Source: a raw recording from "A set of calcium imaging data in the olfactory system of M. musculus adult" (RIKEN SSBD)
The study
In vivo two-photon GCaMP imaging at several stages of the adult mouse olfactory system, comparing activity during nasal airflow and during odors at several dilutions. Most recordings are narrow strips scanned at about 28 Hz to follow single sniff cycles.

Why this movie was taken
It is one trial of a series in olfactory bulb glomeruli; that the signal comes from mitral/tufted cell dendrites is inferred. GCaMP (variant not recorded) brightens when calcium rises. Odor: benzaldehyde 1:2000, read from the file label. Artificial sniffing, one cycle per 0.6 s (inferred). Stimulus times are not recorded; onset at about 43 s is inferred from other trials, and the end is unknown. Both panels show the same 509 x 24 µm strip, 0.66 µm per pixel. Top: fluorescence (gray), lightly smoothed. Bottom: dF/F against the mean of 36-41 s, blurred: black no change, red +30%, yellow +80%, white +150% or more, blue -25%, cyan -50%. 264 frames, 0.106 s apart (each the mean of 3 scans), cover 36.0-63.9 s of a 70 s recording. No motion or bleaching correction, so shifts can mimic signal; detector offset is not subtracted. No structure is labelled. The trial was not chosen for what it shows and may be uneventful.

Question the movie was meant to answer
Does calcium in the strip change around the odor period, where and when, and does it vary with the sniff cycle?

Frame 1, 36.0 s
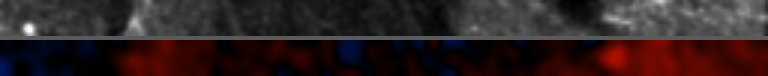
The strip crosses the glomerular layer of the olfactory bulb, where each glomerulus gathers axons from sensory neurons expressing one odorant receptor. These axons release glutamate onto the apical dendrite tufts of mitral and tufted cells, the likely source of this GCaMP signal, while periglomerular and short-axon cells restrain both sides of the synapse. In other work, nasal airflow alone can drive the bulb, mainly because olfactory sensory neurons are sensitive to air pressure [PMC8007577], so dendritic calcium can follow the sniff without odor. Benzaldehyde, expected near 43 s, will test which glomeruli add an odor response, are suppressed or change their sniff locking.

The tissue is now in its pre-odor state, and it is not uniform. Patches of textured neuropil, probably glomerular tufts, are separated by dimmer gaps that may be periglomerular borders or vessels; a compact bright body about 10 µm across could be a juxtaglomerular soma. Calcium sits modestly above its own baseline mean, by roughly 10-15% in the brightest neuropil at one end and 5-10% in a patch near the other, while the middle stays close to baseline. Since this frame samples one moment of a 0.6 s cycle, the elevation may be airflow-driven or spontaneous activity; a small tissue shift could contribute, especially at the sharp neuropil edge.

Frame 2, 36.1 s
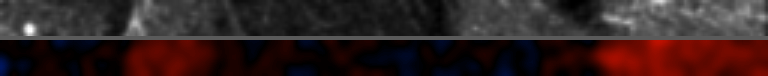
Calcium appears to be climbing together across the tuft neuropil of two separate territories, probably two glomeruli. In the brightest neuropil at one end, the inner and outer parts rise together, to roughly 15% above baseline on average. The smaller patch near the other end becomes more even and sharply bounded, reaching about 10%. The intervening neuropil, including a textured patch beside the bright one, stays near baseline, so this is not a strip-wide brightness change.

Such filling-in would fit mitral and tufted dendrites sharing sensory input and coupled within each glomerulus, as known from other work. The neuropil texture holds its place, which weakens the earlier concern about tissue shift, though focus drift remains possible. The step spans only about a sixth of a sniff cycle, so it could be the rising phase of an airflow response, but one small increment could also be spontaneous activity or noise. Sniff locking would require the same patches to fall and rise again about every 0.6 s.

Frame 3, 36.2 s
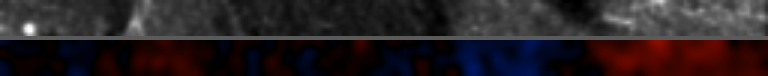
Calcium is now falling in both territories that rose together. The smaller patch drops from roughly 10% above its mean to about 4%, a weak, broken elevation, and the bright neuropil falls from about 15% to 9%, its inner and outer parts together. A rise and fall this brief would suit a sniff-driven volley, in which receptor-neuron input wanes and calcium is cleared from the tufts. Noise or slight focus drift may still contribute to so small a step.

The textured patch beside the bright neuropil has already dipped to about 5% below its mean while its neighbour stays elevated, so the two are probably separate glomeruli. Because the reference averages many sniffs, this could simply be that glomerulus reaching its trough earlier in the sniff; periglomerular or short-axon inhibition is another possibility. Neither sniff locking nor inhibition is established until the same order recurs about 0.6 s later.

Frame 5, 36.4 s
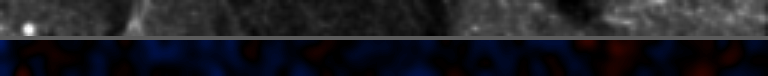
The brief calcium rise in the two outer tuft territories has ended, leaving this stretch of the glomerular layer close to its pre-odor average. The brightest neuropil sheds about 9% within two tenths of a second, most of it in the first tenth, and only scattered flecks remain above the mean; the smaller patch goes from mildly raised to slightly below it. Waning receptor-neuron input and calcium clearance could together produce this low phase between sniffs. The compact bright body barely moves and the neuropil keeps its pattern as well as at other times, so a focus or sideways shift is not needed to explain the loss.

The textured patch beside the bright neuropil behaves differently: its dip, about 5%, persists for a further tenth of a second, then largely recovers while its neighbours stay low. Falling first and recovering first suits a glomerulus slightly ahead in the sniff cycle better than sustained inhibition. If airflow sets this rhythm, the outer patches should rise again near 36.6-36.7 s.

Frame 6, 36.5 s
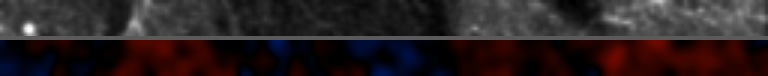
Calcium is rising together again in the two outer tuft territories, as expected if the next sniff is driving receptor-neuron glutamate release onto mitral and tufted dendrites. Much of the brightest neuropil and the smaller patch near the other end go from around baseline to perhaps 5-10% above their means within about 0.1 s. The dim stretch between them stays at or slightly below its mean, and the neuropil texture holds its place, so a strip-wide brightness change or a sideways shift is unlikely to explain this; a focus change could still contribute.

The textured patch beside the bright neuropil also rises, by about as much in this step, but its climb began a frame earlier, from a deeper dip. Having fallen first and now risen first, it may run slightly ahead of its neighbours in the sniff cycle, perhaps because its receptor neurons or its local circuit respond with a shorter delay. One cycle sampled every 0.1 s cannot settle a lead this small.

The rise comes slightly before the 36.6-36.7 s I gave, but the earlier one was already underway at 36.0 s. A peak near 36.7 s would support a 0.6 s rhythm; one partial repeat does not establish it.

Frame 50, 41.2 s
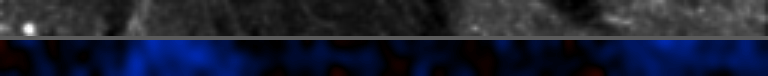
The two outer tuft territories, still in pre-odor airflow, are cycling around a lower calcium level than at the start. Most of the decline came by about 38 s: the brightest neuropil's peaks fell from about 15% to about 3% above its mean and its troughs from near zero to about 8-10% below. Its swing per sniff stays near 12%, so airflow still drives these dendrites about as strongly; a steady component has declined instead. Receptor-neuron adaptation, stronger tonic inhibition or slow focus drift could do this. Uniform bleaching fits poorly, since the dim neuropil beside the compact bright body stays near its mean.

The 0.6 s rhythm is now well supported, because both territories have risen and fallen through about eight successive cycles, well above the noise. After a shared peak near 40.8-40.9 s the bright neuropil is about 8% below its mean and the smaller patch about 12% below. The textured patch cycles too, by about 8%, and averages some 0.06 s ahead of both. That fits a separate glomerulus with its own sniff phase rather than one being inhibited. The decline precedes the expected benzaldehyde onset, so it should not be counted as odor suppression.

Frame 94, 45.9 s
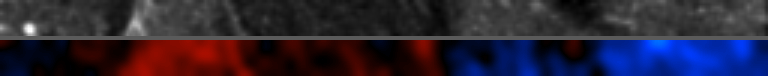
Benzaldehyde has probably split two glomeruli that earlier rose and fell together with airflow. The smaller tuft territory jumps from about 9% below its pre-odor mean to nearly 20% above it between 43.5 and 44.0 s, with the rise filling it edge to edge. Its calcium still cycles on this raised level, troughs near 7% and peaks of 20-27%, most recently easing from one near 45.7 s. That suits receptor neurons exciting mitral and tufted dendrites on each sniff before calcium fully clears.

The brightest neuropil first reaches about 9% at 44.1 s, its last ordinary-sized peak, then loses calcium over about a second, settling about 20% below its mean by 45.4 s with only weak sniff modulation left. Either receptor neurons reduce their release or periglomerular and short-axon cells inhibit it; in other work, suppressed mitral/tufted calcium was nearly always matched by less glutamate input [PMC8059884]. The textured patch beside it falls only to about 5% below.

The dim middle rises about 8% at onset and fades, while a thin process at its far edge jumps to about 35% near 44 s and decays to about 10% by 45.5 s, perhaps a briefly driven, adapting neighbour. Tissue shifts of about half a micrometre may add to these small patterns, but not to opposite signs in whole territories.

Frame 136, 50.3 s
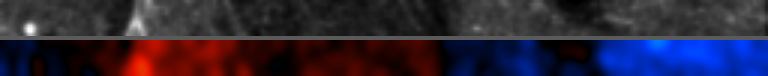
The smaller tuft territory is still responding, several seconds after the probable benzaldehyde onset, and its calcium remains strongly sniff-modulated. Over the latest cycle it peaks around 30% above its pre-odor mean near 49.9-50.0 s, falls to about 12% by 50.2 s, then begins to recover. The whole patch follows this course within its own borders, as expected if each sniff renews receptor-neuron glutamate release and coupled mitral and tufted dendrites respond together. Peaks have recurred every 0.6 s since 45.7 s and have, if anything, grown, so there is no sign of adaptation.

These peaks now come about 0.08 s later in the sniff cycle than before odor, while the textured patch moves by only about 0.02 s. Odorant transduction probably adds a slower excitation than airflow alone; a trial with increased airflow instead of odor shows little such delay in this territory.

A bright wedge at this territory's edge, possibly a thick dendrite or juxtaglomerular cell, rises further, to roughly 45-50% at its base, and stays near 20% in the trough. A lateral tissue shift of well under a micrometre could add to that steady part.

The opposite neuropil remains about 20% below its mean, its swing cut from about 12% to about 4%. Continued suppression fits better than drift, because the level has been flat since it settled.

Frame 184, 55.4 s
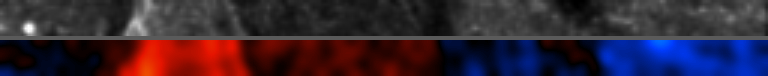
The smaller tuft territory is still driven on each sniff about 12 s after the probable benzaldehyde onset, with no clear adaptation. Its interior calcium falls to roughly 11% above the pre-odor mean at 55.0-55.1 s, climbs within about 0.2 s to 30% at 55.3 s, then starts to ease. This peak comes about nine 0.6 s cycles after the one near 50 s, and keeps the later phase that odor brought. Receptor neurons probably still release glutamate in bursts onto these dendrites.

The wedge and a thin process at the opposite border stay brighter than the interior in parts, so slower-clearing calcium or a small tissue shift may add a steady component there.

The dim middle has crept from about 3% to 6-11% up with hardly any of this cycle, so scattered light is unlikely; weak tonic activity or focus drift fits better. The far bright neuropil remains about 16-20% down, with a residual swing near 4% and no trend across these sniffs. A level held this steady for ten seconds fits sustained suppression better than progressive drift, but only its end can show whether it is reversible.

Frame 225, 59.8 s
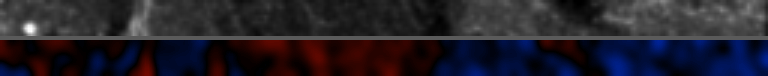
Benzaldehyde has probably ended in this interval, and both opposite responses have reversed, but not together. The bright neuropil escapes suppression abruptly: within about 0.3 s, from 55.5 to 55.8 s, it goes from 18% below its mean to 13% above, and its sniff cycling returns at once. It then overshoots, peaking at 23% near 56.5 s and 19% near 57.0 s, before settling by about 58.2 s into ordinary swings of about 7% either side of the mean. Receptor terminals rested during the odor, or rebound excitation of mitral and tufted dendrites, could produce such an overshoot.

The smaller territory's excitation outlasts that release by about two seconds. Its peaks are still 30% at 55.8 s and 27% at 57.1 s, then fall to 11% at 58.3 s and 7% by 58.9 s; it dips about 3% below its mean by 59.8 s. Falling odor concentration may stop suppressing one glomerulus before it stops exciting the other, or odorant may leave these receptors slowly.

The sharp, reversible recovery argues against drift as the cause of the suppression. The wedge base and dim middle remain up by less, about 5-10%; paired gains and losses along the wedge's border point to a small tissue shift there.

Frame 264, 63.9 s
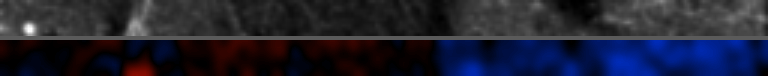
With benzaldehyde probably gone, the two outer tuft territories keep small, roughly synchronous airflow cycles, as before odor. The bright neuropil swings by about 12% for most of this interval, close to its pre-odor swing, then sinks slowly: its last cycle runs from about 10% below its mean at 63.4 s to 3% below at 63.7 s, and it is 12% down again at 63.9 s. The smaller territory climbs from 5% below at 63.4 s to 2% above at 63.7 s. Its peaks are uneven, with 16% at 60.6 s and 12% at 62.5 s among smaller ones, so some sniffs still recruit it more strongly. Airflow evidently still triggers receptor-neuron release.

The smaller territory's peaks have moved back most of the way toward their earlier pre-odor phase, which ties the delay to odor rather than to the sniffing rhythm. The renewed, full-sized cycling of the bright neuropil likewise supports reversible suppression; the slow late decline resembles the one at the start and could be adaptation or focus drift.

The textured patch sits 4-8% down with a smaller swing than before odor, still ahead of its neighbours. The wedge's base cycles between about 3% and 22% and stays about 10% above its upper part, which fits tissue displacement better than lasting odor-evoked calcium.

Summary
In olfactory bulb glomeruli, receptor neurons excite mitral and tufted dendrites, the likely GCaMP source, while local interneurons restrain both. From 36.0 s, nasal airflow alone made two outer tuft territories rise and fall together every 0.6 s, by about 12%. Their level fell over the first two seconds, but the swing per sniff stayed similar. A textured patch between them cycled about 0.06 s earlier.

Benzaldehyde then appears to have split them. From 43.7 s the smaller territory was excited, swinging between about 7-13% and 20-31% above its mean for 12 s. The brightest neuropil made one more ordinary peak at 44.1 s, then lost calcium over about a second. It stayed 16-22% down, its cycling cut to about a third. A thin process at the edge of the dim middle rose to about 35% near 44 s and faded.

Suppression ended sharply at 55.5-55.8 s, followed by an overshoot peaking at 23% near 56.5 s. The smaller territory's excitation lasted until about 58-59 s. Airflow cycling continued in both to 63.9 s.

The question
Yes, within one trial. Calcium changes with opposite signs in two probable glomeruli: excitation in the smaller territory (43.7 to about 58 s) and suppression in the brightest neuropil (about 44.5-55.6 s). Both follow the sniff. During odor the swing grows in the smaller territory, and its peaks come about 0.08 s later in the cycle, then return most of the way afterward; the textured patch shifts by only 0.02 s and drops about 6%. In the trial with increased airflow, the bright neuropil is instead strongly excited and the smaller territory's phase moves by no more than about 0.02 s, so neither the suppression nor the delay is a general result of stronger nasal drive.

The sharp end and steady level make a reversible odor effect much likelier than drift; measured tissue shifts were about a micrometre or less. Relative sniff phase can be measured, but not absolute phase or latency without valve and sniff records, and one trial cannot show reliability. Percentages include detector offset, so true changes are probably larger.

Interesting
1. Suppression flattens airflow cycling as well as lowering calcium. Other work found suppressed mitral/tufted calcium nearly always matched by suppressed glutamate input [PMC8059884], which favors reduced receptor-neuron release over direct inhibition of the dendrites; a low-calcium floor could also hide cycling. I am confident of the flattening, not the cause. Imaging receptor axons and tufts together, with and without GABA-B blockade, would separate these.

2. Release is asymmetric: the suppressed neuropil rebounds for about two seconds while the other territory is still excited. Rested terminals or rebound excitation could cause the overshoot, and falling odor could end suppression first. Confidence is moderate. Repeated trials with varied odor duration and concentration would test it.

3. Odor delays the excited territory's sniff peaks, whereas airflow barely does. Slower odorant transduction added to the airflow response, or a longer response that peaks later, could explain it. Confidence is moderate: the shift is clear over many cycles but less than one frame. Faster sampling across dilutions would show whether phase carries odor information.

